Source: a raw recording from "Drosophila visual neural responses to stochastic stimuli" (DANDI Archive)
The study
The authors altered ion channel expression in single neuron types of the fly's motion-detection circuit, to ask how the timing of excitatory and inhibitory inputs bears on the speed tuning of the direction-selective T4 and T5 cells. Neurons in the optic lobe of living flies were imaged by two-photon microscopy during visual stimulation.

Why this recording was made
It is one of many, from control and manipulated flies, and was not chosen for what it shows; it may be uneventful. This female fly expresses the bacterial sodium channel NaChBac in Mi1, an excitatory medulla input to T4. The single panel shows Mi1 axons with GCaMP6f (brighter when calcium rises; 930 nm excitation). The clip lasts about 60 s: 195 frames, each averaging 4 raw frames, about 0.31 s apart if the stated 13 Hz is right (a series header says 3 Hz). Averaging hides faster changes. What was shown to the fly during the clip is not stored. Stripes or uniform flicker are probably stray stimulus light; black margins and jumps can come from motion correction (6 raw frames were moved back). Contrast is fixed within this movie only, the image may be rotated or mirrored, and the scale is unknown.

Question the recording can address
Does calcium signal in these Mi1 axons change over the minute, and if so where and when?

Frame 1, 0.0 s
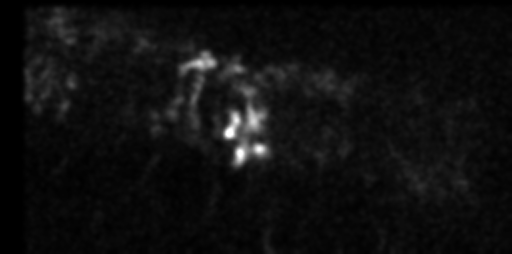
Mi1 neurons carry brightness information through the medulla of the fly's optic lobe, about one per column, each column serving one point in visual space. From other work, the lamina neuron L1 inhibits Mi1 with glutamate and releases it when light brightens, so Mi1 depolarises to light increments. Calcium then enters its terminals in the deep medulla and drives acetylcholine release onto T4 dendrites, where Mi1 input combines with differently timed excitation and inhibition to give direction selectivity. NaChBac adds a slowly inactivating, voltage-gated sodium current, which could amplify or prolong Mi1 depolarisation and so shift that timing; a single recording without a control cannot show this.

At the start, GCaMP6f signal is very uneven across the Mi1 arbors. A small neighbouring group contains several intense, compact swellings, probably synaptic varicosities, while a thin neurite joins a moderately bright, sideways-spreading branch nearby, and processes farther away are barely above background. Those few cells may hold high calcium, through local visual drive or NaChBac-raised excitability, but stronger reporter expression or a better position in the focal plane would look the same. Only changes over time, within the same varicosities, can separate activity from these fixed differences.

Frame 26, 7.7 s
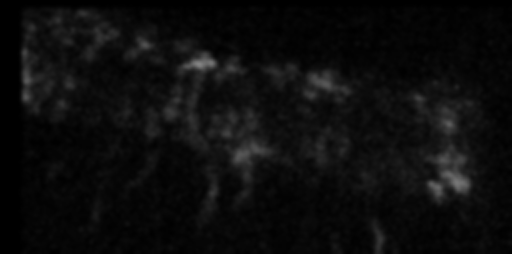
Calcium in these Mi1 axons rises and falls column by column rather than in unison. The intense varicosities from the start fade to about a third of their signal within 0.9 s, flare again at 2.5 s, are weak at 3.7 and 5.2 s, partly recover at 6.5 s and are faint now. So their early brightness was largely activity, not just reporter level or position in the focal plane. Adjacent elongated varicosities take a different turn, peaking at 0.9 and 4.0 s, while the sideways branch is strongest at 1.8 s. At 6.5 s another unit lights along its whole depth, from upper arbor through connecting neurite to lower swellings, as expected if depolarisation spreads through one Mi1 axon; by 7.7 s it has dimmed while a farther group is brighter.

A thin neurite below the cluster also appears abruptly at 7.4 s and then fades. Such steep rises and slower falls, at different times in different processes, are the shape GCaMP6f gives to brief calcium entry and are hard to produce by focal movement. Local light changes could drive this mosaic, but NaChBac could also generate large spontaneous depolarisations in single Mi1 cells; without the stimulus record these cannot be separated.

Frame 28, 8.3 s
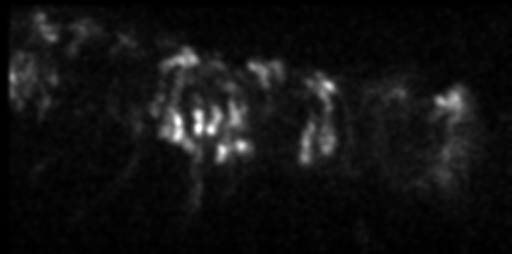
Calcium now rises in several neighbouring Mi1 axons almost together, so the column-by-column description needs adjusting: columns can also be recruited as a group. At 8.0 s one pair of upper branches lights first, while the varicosities below and beside it are only faintly visible; by 8.3 s that pair is fading and a row of compact varicosities is intense. A unit farther along brightens in both its upper arbor and its lower swellings, as expected if depolarisation spreads through the axon. A rise within one frame is fast enough for GCaMP6f reporting voltage-gated calcium entry.

A light increment covering several columns could recruit them together; near-coincident NaChBac-driven events are also possible. The tissue shifts sideways in this frame but the arbors stay sharp, and the thin neurite that fades has been declining since 7.4 s, as its own calcium event would. At the far unit, the lower swellings peaked at 7.7 s and are dim again before the upper arbor jumps at 8.3 s; at 4.9 s, too, the arbor was bright over weak swellings. The two levels there probably belong to different axons.

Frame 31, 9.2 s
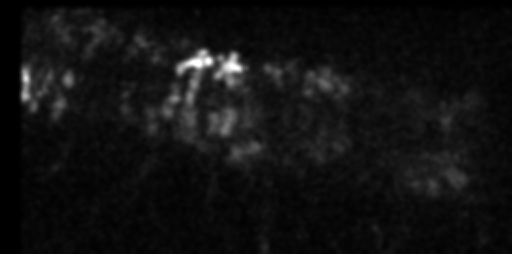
The calcium rise shared by these Mi1 columns collapses within about 0.6 s, then activity returns in other processes. The compact lower varicosities and the farther unit dim together by 8.6 s and are faint by 8.9 s, a pace compatible with calcium clearance and GCaMP6f decay. This does not exclude NaChBac: in other fly neurons its potentials are transient, lasting more than 100 ms (PMC12487611), and one of a few hundred milliseconds would fit inside one or two averaged frames.

At 9.2 s two neighbouring upper arbors flare, one with part of its descending neurite, along with a few varicosities at the tissue edge, while the lower varicosities stay weak. The arbors that lit at 8.0 s were a different pair, so this is recruitment of other columns, not a repeat of one event. Upper arbors can therefore be active without the swellings beneath them, and lower swellings without the arbors. Upper and lower parts may belong to different cells, or calcium may rise separately in different layers of an axon. The sideways branch fades and flares with its neighbours and stays sharp at 9.2 s, so focal movement is a poor explanation.

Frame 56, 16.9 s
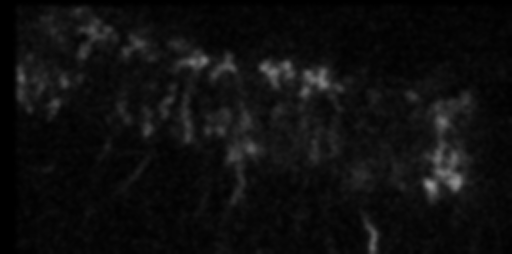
Calcium now rises at several levels of the Mi1 cluster, and neighbouring columns take turns. After a dim, blurred moment at 10.5 s, many processes jump together at 11.4 s. One upper arbor and its descending neurite then stay bright to 13.5 s and fade by 15.7 s. The elongated swellings below are bright over the same period but rise in separate steps, at 12.3, 13.2 and 14.5 s, so their calcium entry repeats instead of holding at a plateau. Arbor and swellings may be one depolarised axon, or two axons with overlapping activity; the swellings had also fired without the arbor at 8.3 s.

The lowest varicosities beside them peak at 12.9 s. At 13.8 s an elongated process near the far unit flares from almost nothing and fades over about 1.2 s, as an Mi1 axon with its own event would. By 15.7 s the adjacent unit's upper arbor and a mid-depth swelling are intense while the first unit is dim, an exchange hard to explain by focus. The far unit's upper arbor and lower swellings light together at 15.4 s, then both fall by 16.6 s; at 16.9 s only the lower swellings are rising again, as a second event.

Repeated light-driven input or repeated NaChBac depolarisations could produce these series; control responses and the stimulus record would be needed to tell.

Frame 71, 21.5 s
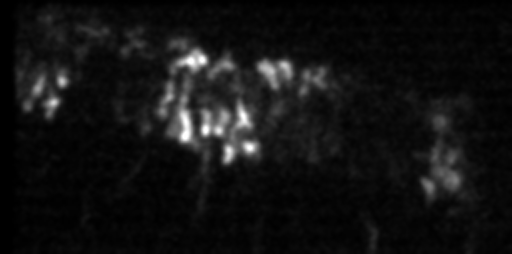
Neighbouring Mi1 axons go from taking turns to being active together. After a quiet moment at 17.8 s, one upper arbor and two elongated swellings flare, both strongest at 18.8 s; at 19.7–20.0 s these are weaker while adjacent swellings, the lowest varicosities and the next upper arbor have risen. Most dim at 20.9 s, then by 21.5 s nearly the whole cluster and the tissue-edge group are bright. The upper arbor that led at 18.8 s had partly recovered at 20.9 s and weakens as its neighbours peak, so focus or overall brightness alone cannot explain the pattern.

A light increment spanning these columns would probably recruit them like this; coincident NaChBac-driven depolarisations remain possible. The second drop within 0.9 s argues against one sustained plateau.

The far unit's upper arbor peaks at 20.3 s over weak lower swellings, and the swellings peak at 21.2 s once the arbor is dark, further evidence that two axons lie there. Thin neurites leave the band only beyond the lower swellings. Mi1 axons end in the medulla, so these neurites probably lead distally toward the cell bodies, and the upper arbors would then be the terminal, deeper end.

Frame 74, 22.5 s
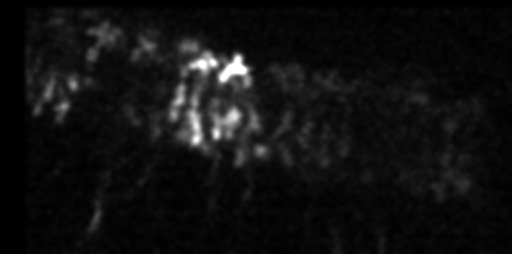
The Mi1 axons leave their shared calcium rise at different times, and one neighbour fires as the others decay. The farther upper arbors, the far unit and the lowest varicosities weaken progressively by 22.2 s, and the tissue-edge group peaks at 21.8 s before fading. The first unit's upper arbor, descending neurite and lower swellings stay bright for the full second. The adjacent upper arbor, dim until 22.2 s, then becomes one of the brightest structures in view within one frame, with a mid-level swelling below it, probably on the same axon. Its neighbours keep their outlines, so a focal shift is an unlikely cause.

So the group's drop at 20.9 s says little about plateaus in single cells, and I leaned on it too heavily. Sustained and abrupt signals side by side fit NaChBac depolarisations differing between cells, but local light differences could produce the same pattern.

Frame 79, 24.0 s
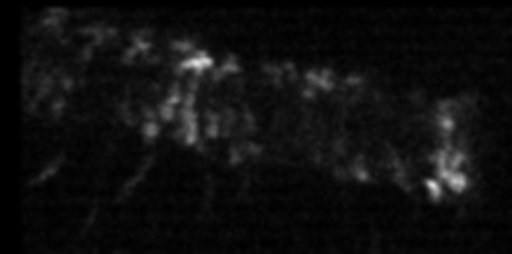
Calcium clears at different rates in neighbouring Mi1 axons, and activity then appears in other processes. The upper arbor that flared at 22.5 s is weaker at 22.8 s and faint by 23.1 s, and the swelling below it declines in step, which supports their belonging to one axon. That pace fits a brief depolarisation followed by calcium clearance and GCaMP6f decay. The first unit's arbor stays bright until 23.4 s, about 2 s in all, so its calcium entry probably continued or repeated; the lower swellings brighten again at 23.1 s, which favours repetition. NaChBac or ongoing local light drive could explain this. By 24.0 s these swellings have faded more than the arbor, so they may be on another axon.

At 23.4 s a neurite on the tissue-edge side of the cluster appears together with the small swelling it joins, and both then fade, as expected of one more Mi1 axon having a calcium event. At 24.0 s the far unit's lower swellings and the stem above them brighten sharply while the upper arbor beside them stays almost dark. That fits depolarisation along one of two neighbouring far axons. The tissue blurs briefly at 23.7 s, but the outlines are back by 24.0 s.

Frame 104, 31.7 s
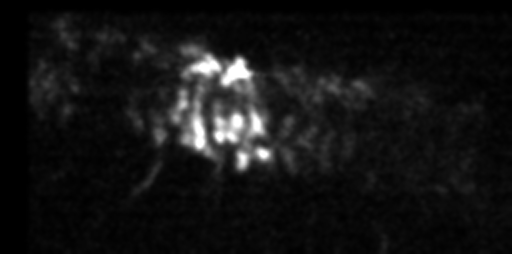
Calcium passes among separate Mi1 columns, then rises strongly in one contiguous cluster. The far unit's signal has largely gone by 25.2 s, when the upper arbor beside the first unit flares. At 26.5 s an intermediate unit lights from upper arbor to lower swellings while the cluster is dim. One frame later it has faded, and a basket of swellings next to it is lit with a neurite below, probably a neighbouring axon with its own input. The tissue-edge group rises from 27.7 s and peaks at 28.3 s.

Within the cluster the parts fire in sequence: the elongated lower swellings at 28.6 s, the lowest varicosities at 29.2–29.5 s, and the upper arbor nearer the tissue edge at 30.2–30.5 s. Such separate timing suggests overlapping axons more readily than one axon lighting layer by layer. After a quiet moment at 31.1 s, both upper arbors, their neurites and all the varicosities below are intense by 31.7 s, while distant columns stay faint. The rise took about 0.6 s. A local light increment could recruit these cells together, as could coincident NaChBac-driven depolarisations.

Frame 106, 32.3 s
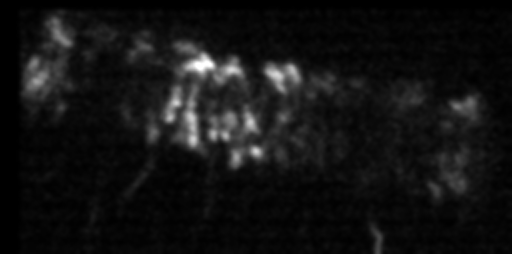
The shared calcium rise in the Mi1 cluster breaks up while other columns switch on, so activity is redistributed rather than lost everywhere. The cluster's lower varicosities dim stepwise from 31.7 to 32.3 s. Of its two upper arbors, the one nearer the tissue edge stays bright, while its neighbour holds until 32.0 s and then falls by half. The decline fits calcium clearance and GCaMP6f decay after a brief input; the arbor that stays bright probably still has calcium entering.

The tissue-edge group brightens at 32.0 s, before much changes in the cluster's outline, so a real calcium rise is likely there. At 32.3 s a pair of upper arbors beyond the cluster flares within one frame, with little signal below, and the far unit begins to rise weakly at both levels. A thin neurite well away from these columns also lights, probably part of another axon with its own event. Moving light could recruit columns in this order, as could independent NaChBac-driven depolarisations.

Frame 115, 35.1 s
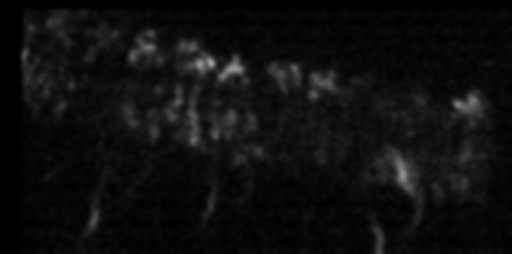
The Mi1 cluster's shared calcium rise ends, and brief events follow in single axons. The arbor nearer the tissue edge stays intense until 32.6 s, then fades with most varicosities by 33.2 s. At 33.5–33.8 s the elongated lower swelling below it and an adjacent varicosity brighten while both upper arbors are weak, and the neurite running distally beneath them lights at the same time. Swellings and neurite together look like one axon, separate from the arbor above. Then, between 34.2 and 34.5 s, the neighbouring upper arbor and a mid-level swelling flare together while the other cluster arbor barely changes, and both are much dimmer by 35.1 s.

This pairing resembles that at 22.5 s and strengthens the one-axon reading. Such brief, isolated depolarisation could be NaChBac-driven or a response to local light. Here it leaves no plateau.

The far unit's upper arbor is lit at 33.2–33.5 s and again at 35.1 s, its lower swellings at 34.5 s, so the two alternate as separate axons would. An elongated process beside them flares by itself at 35.1 s, with the abrupt onset of a calcium event.

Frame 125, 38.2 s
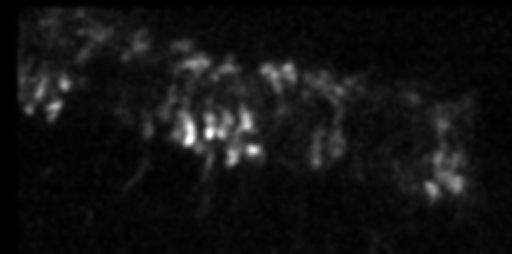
Mi1 activity passes from isolated axons to a rise shared by several columns. The far unit's upper arbor is intense and its lower swellings moderately bright at 35.7 and 36.0 s, both weakening by 36.6 s; two neighbouring axons active together would look like this, as would one axon depolarised throughout. At 36.3–36.6 s the cluster's lowest varicosities rise, and the basket of swellings near the intermediate unit lights again with its own neurite. At 36.9 s the same upper arbor and mid-level swelling that flared at 34.5 s brighten together within one frame while adjacent columns stay dim; both are at less than half of that by 37.2 s. Repeated brief events in one axon could be NaChBac-driven or answer local light changes.

The tissue-edge group and two arbors beyond the cluster rise at 37.5 s, and the intermediate unit and the far unit's lower swellings jump at 37.8 s. By 38.2 s the cluster's lower varicosities are intense, while the arbors above them change little. Widespread light drive or coincident intrinsic depolarisations could recruit them. The lower swellings again act without the upper arbors, as separate axons would.

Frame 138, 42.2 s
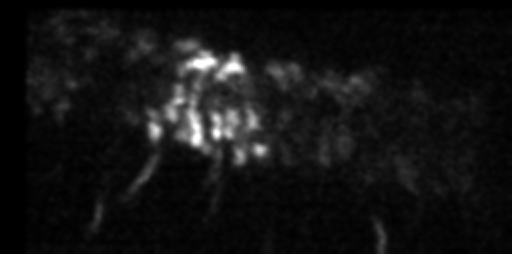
Calcium in this Mi1 cluster collapses, then returns in stages as different groups of swellings join in. By 38.8 s the lower varicosities, far unit and tissue-edge group have all dimmed, although the cluster's outline remains; this fits calcium clearance after a shared drive ended. At 40.0–40.3 s the familiar upper arbor and mid-level swelling flare with little change elsewhere in the cluster, further supporting a single axon. It was also active at 34.5 and 36.9 s, but three flares do not establish a rhythm. By 40.9 s this pair is weak and the same lower varicosities as at 38.2 s are bright again beneath dim arbors. The other arbor joins at 41.5 s, and both arbors, descending neurites and lower swellings are intense at 42.2 s, while distant columns are faint.

These recurring combinations suggest overlapping axons more readily than independent layers in one cell. Local light or NaChBac-driven depolarisation could recruit them. A neurite on the tissue-edge side brightens at 39.7 s, while the cluster is dim, and strongly at 42.2 s. Both times the small swelling it joins brightens with it, so it is probably a further axon reporting its own calcium.

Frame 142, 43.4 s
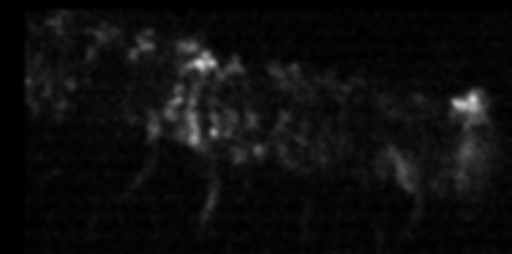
The Mi1 cluster's shared calcium rise ends axon by axon, and activity moves to the far end of the row. Of its two upper arbors, the one farther from the tissue-edge group drops by half by 42.5 s. Its neighbour stays intense, together with its descending neurite and the lower swellings, until 42.8 s; all three then fade by 43.4 s, with the arbor last. One axon depolarised throughout could explain this, but the lower swellings acted without that arbor at 40.9 s, so two axons losing their input together are at least as likely. The staggered exits suggest that calcium entry stopped at different times in the two arbors, and the slower fade fits clearance plus GCaMP6f decay.

The far unit's upper arbor, barely visible at 42.5 s, brightens strongly within one frame and is intense at 43.1–43.4 s, while its lower swellings stay weak, so only one of the axons there is active. Displaced local light or a NaChBac-driven depolarisation could recruit it. At 43.4 s a distal neurite below the cluster and the elongated process near the far unit also light, probably as separate axons begin their own events.

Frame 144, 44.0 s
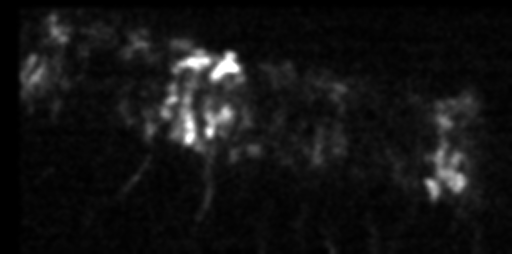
The central Mi1 axons enter calcium again within about 0.6 s of their last fade, so the pause at 43.4 s was brief. The elongated lower swellings and the compact varicosity beside them jump first, at 43.7 s, together with the neurite running distally beneath them, while both upper arbors rise only slightly. By 44.0 s both arbors are intense. The farther arbor goes from dim to one of the brightest structures in a single frame, and a mid-level swelling rises with it, again supporting one axon.

Voltage should cross an axon this short in far less than 0.3 s, so the lower-first order more likely means that the lower swellings and their neurite form a separate axon with earlier input; local calcium entry within one axon is a less likely alternative. The lowest varicosities stay dim, so recruitment is selective. Renewed local light or repeated NaChBac-driven depolarisation could cause it.

The tissue-edge group also rises. At the far unit the upper arbor is decaying while the lower swellings jump within one frame, which fits two axons firing in turn.

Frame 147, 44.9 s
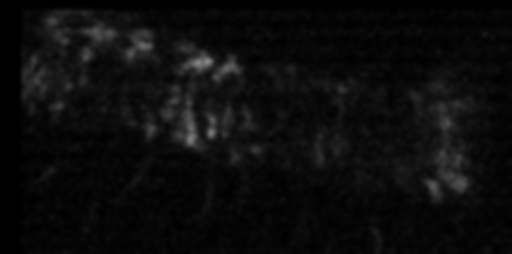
The Mi1 axons stop taking in calcium almost together, and the cluster's brief second rise decays without a plateau. Both upper arbors, the descending neurite and the lower swellings dim step by step over 0.9 s while largely keeping their outlines, losing about 30–40% in the first frame, as expected if depolarisation ended soon after 44.0 s and calcium clearance plus GCaMP6f decay followed. The farther arbor loses the most, and the mid-level swelling paired with it fades early, again fitting one axon. A NaChBac depolarisation of a few hundred milliseconds, as recorded in other neurons, would fit within this event, so the lack of a long plateau neither supports nor excludes the channel as its cause.

The far unit's lower swellings and the tissue-edge group hold until 44.3 s, then fall, while a small arbor between that group and the cluster strengthens slightly. A thick distal neurite lights at 44.3 s and fades within two frames while nothing in the cluster rises with it. It behaves as part of another axon with its own brief event.

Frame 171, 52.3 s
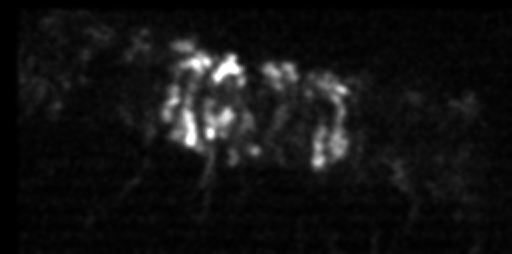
Several subsets of Mi1 processes take up calcium in turn, then many central columns join at once. At 45.8 s the arbors beyond the cluster and the far unit's lower swellings are bright; at 46.2 s the upper arbor nearer the tissue edge and its neurite are bright over weak lower swellings, and by 47.4 s most of the cluster is quiet. At 48.6 s mid-level swellings and the lowest varicosities light without any matching arbor. The farther arbor and its paired mid-level swelling are intense at 49.8 s, dark at 51.1 s and intense again at 52.3 s, more support for one axon. The elongated lower swellings fire at 49.8, 50.8 and 52.3 s, falling almost to baseline between the first two, whether the arbors above are weak or strong, so they probably belong to a separate axon.

At 52.3 s both arbors, the pair beyond and the whole intermediate unit are bright, while the tissue edge and far unit are faint. Local light or coincident NaChBac-driven depolarisation could explain this. The elongated process near the far unit has its own flares at 47.1 and 49.8 s, the first while the cluster is quiet, so it too is probably an independent axon.

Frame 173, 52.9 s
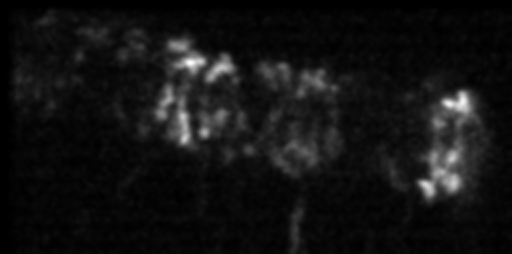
Calcium rises at both levels of the far Mi1 unit as the central columns begin to decay. The far unit's upper arbor and lower swellings appear together at 52.6 s and are intense by 52.9 s, with faint neurites linking the two levels. Either one axon is depolarised throughout, or the two axons that have often fired separately here are now recruited together; their earlier independence favours the second.

The main cluster dims gradually with its outline intact, as expected from clearance and GCaMP6f decay, and the nearer arbor and elongated lower swellings outlast the farther arbor. Displaced local light or independent NaChBac-driven events could recruit the far axons.

The intermediate unit also hands over to a neighbour: its lower swellings fade while a basket of differently placed swellings lights beside them together with a thick distal neurite, the same combination as at 26.8 and 36.6 s. This is probably another Mi1 axon switching on. The elongated process near the far unit had its own brief rise at 52.6 s and is already fading.

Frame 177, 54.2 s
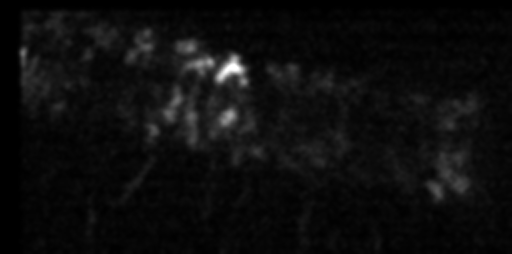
Calcium clears from the far Mi1 unit unevenly, and one central axon then fires as that decay finishes. The far unit's upper arbor halves by 53.2 s and is weak by 53.5 s, while its lower swellings stay bright until 53.5 s and fade to about a quarter by 54.2 s. The elongated process beside them has a second small rise at 53.2–53.5 s and subsides without the others following. Different decay at the two levels fits two axons that were recruited together at 52.9 s but lost their input at different times; slower clearance in one layer of a single axon is possible but less likely.

By 54.2 s, the central cluster's farther arbor and its mid-level swelling flare together within one frame while the nearer arbor keeps dimming. This repeated pairing again supports one axon. Local light or a NaChBac-driven event could trigger it; no plateau can be judged yet.

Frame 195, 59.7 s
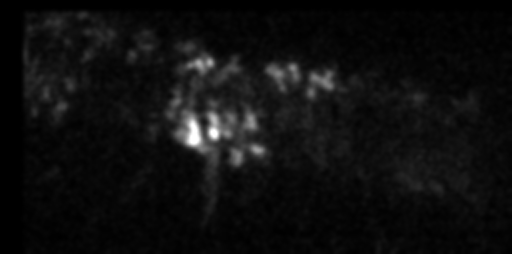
Calcium keeps passing between subsets of Mi1 axons until the end of the minute. The farther arbor and its mid-level swelling peak at 54.5 s and fade together by 55.1 s, so their flare was brief, while the far unit's upper arbor and one arbor beyond the cluster brighten. At 56.0–56.6 s the elongated lower swellings and compact varicosity beside them are intense, and by 57.2–57.8 s most of the cluster is nearly dark, again without a lasting plateau. At 58.5–59.1 s the arbors beyond the cluster, the tissue-edge group and the nearer upper arbor fire.

The lower swellings, weak while that arbor was bright at 58.8 s, are intense again at 59.7 s, now with the lowest varicosities. They probably form an axon distinct from that arbor's. A neurite beneath them flares at 58.8 s while they are weak and again with them at 59.7 s, so more than one axon may run there. The mid-level swelling rises modestly at 59.7 s while the farther arbor stays dim; the lowest varicosities' axon, active now, probably overlaps it. Whether light or NaChBac drives these recurring events remains unresolved.

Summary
From other work, Mi1 neurons carry light-increment signals to T4, roughly one cell per column, through depolarisation, calcium entry and acetylcholine release. Here, GCaMP6f shows brief calcium events in small, changing subsets of Mi1 processes throughout the minute. Compact swellings dominate at 0.0 s. Much of the central cluster and the tissue-edge group are active at 21.5 s, and both central arbors with their neurites and lower swellings at 31.7 and 42.2 s. At 35.1 s the cluster is weak while a far arbor and a neighbouring process are lit. Both central arbors rise again at 44.0 s and decay by 44.9 s. Two far axons probably fire together at 52.9 s, and lower swellings dominate at 59.7 s.

A typical event rises within one or two frames and loses half its signal in about 0.3–0.6 s, as expected from calcium clearance and GCaMP6f decay; one arbor stayed bright for 2–3 s. Thin neurites show the same transients at their own times, so their coming and going is mostly calcium, not focus. Visual drive and NaChBac-driven depolarisation both remain possible causes.

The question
Yes: the calcium signal changes repeatedly and locally, with no trend over the minute (mean signal in successive thirds agrees within about 1%). The strongest evidence is in the central cluster: the arbor farther from the tissue edge goes from dim to near its maximum within one frame at 22.5, 34.5 and 44.0 s while some neighbours change little, and lower swellings brighten under weaker arbors at 38.2 and 59.7 s. Activity is nearly independent between distant columns. Brief blur and sideways jumps affect a few frames but do not explain these events.

The trigger is not recorded. Abrupt events were also frequent in clips from two other NaChBac flies (about 17 and 24 a minute at a given place, 14 here) and rarer in one well-recorded control (6) and one slowpoke fly (9). A second control was too dim to trust, and the stimuli are unknown, so this only suggests an effect of NaChBac. In Kenyon cells NaChBac lowered excitability despite its transient depolarisations (PMC12487611), so its effect on Mi1 cannot be assumed.

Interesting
1. One upper arbor and a mid-level swelling flare together (22.5, 34.5, 36.9, 49.8, 54.2 s), about 18 times in the minute at irregular intervals near 2.8 s. They probably belong to one axon firing in brief bursts; I am fairly sure, because the swelling's remaining signal follows the lowest varicosities, as overlap would give. Recording in darkness, with controls, would show whether the bursts are intrinsic and need NaChBac.

2. Lower swellings often fire without the arbor above (33.8, 38.2, 59.7 s), and far upper and lower parts mostly fire at different times. The elongated swelling and the varicosity beside it follow each other almost perfectly, and their neurite often lights with them, so they probably form an axon separate from the arbor. Independent calcium entry by layer is less likely; sparse labelling with volumetric imaging would decide.

3. Columns join shared rises together but leave at different times (21.5–22.5, 42.2–43.4 s). Input may be common while its duration, or NaChBac level, differs between cells. I am fairly sure of the staggering, not the cause. Known uniform flashes and per-cell measurement of tagged NaChBac could test this.

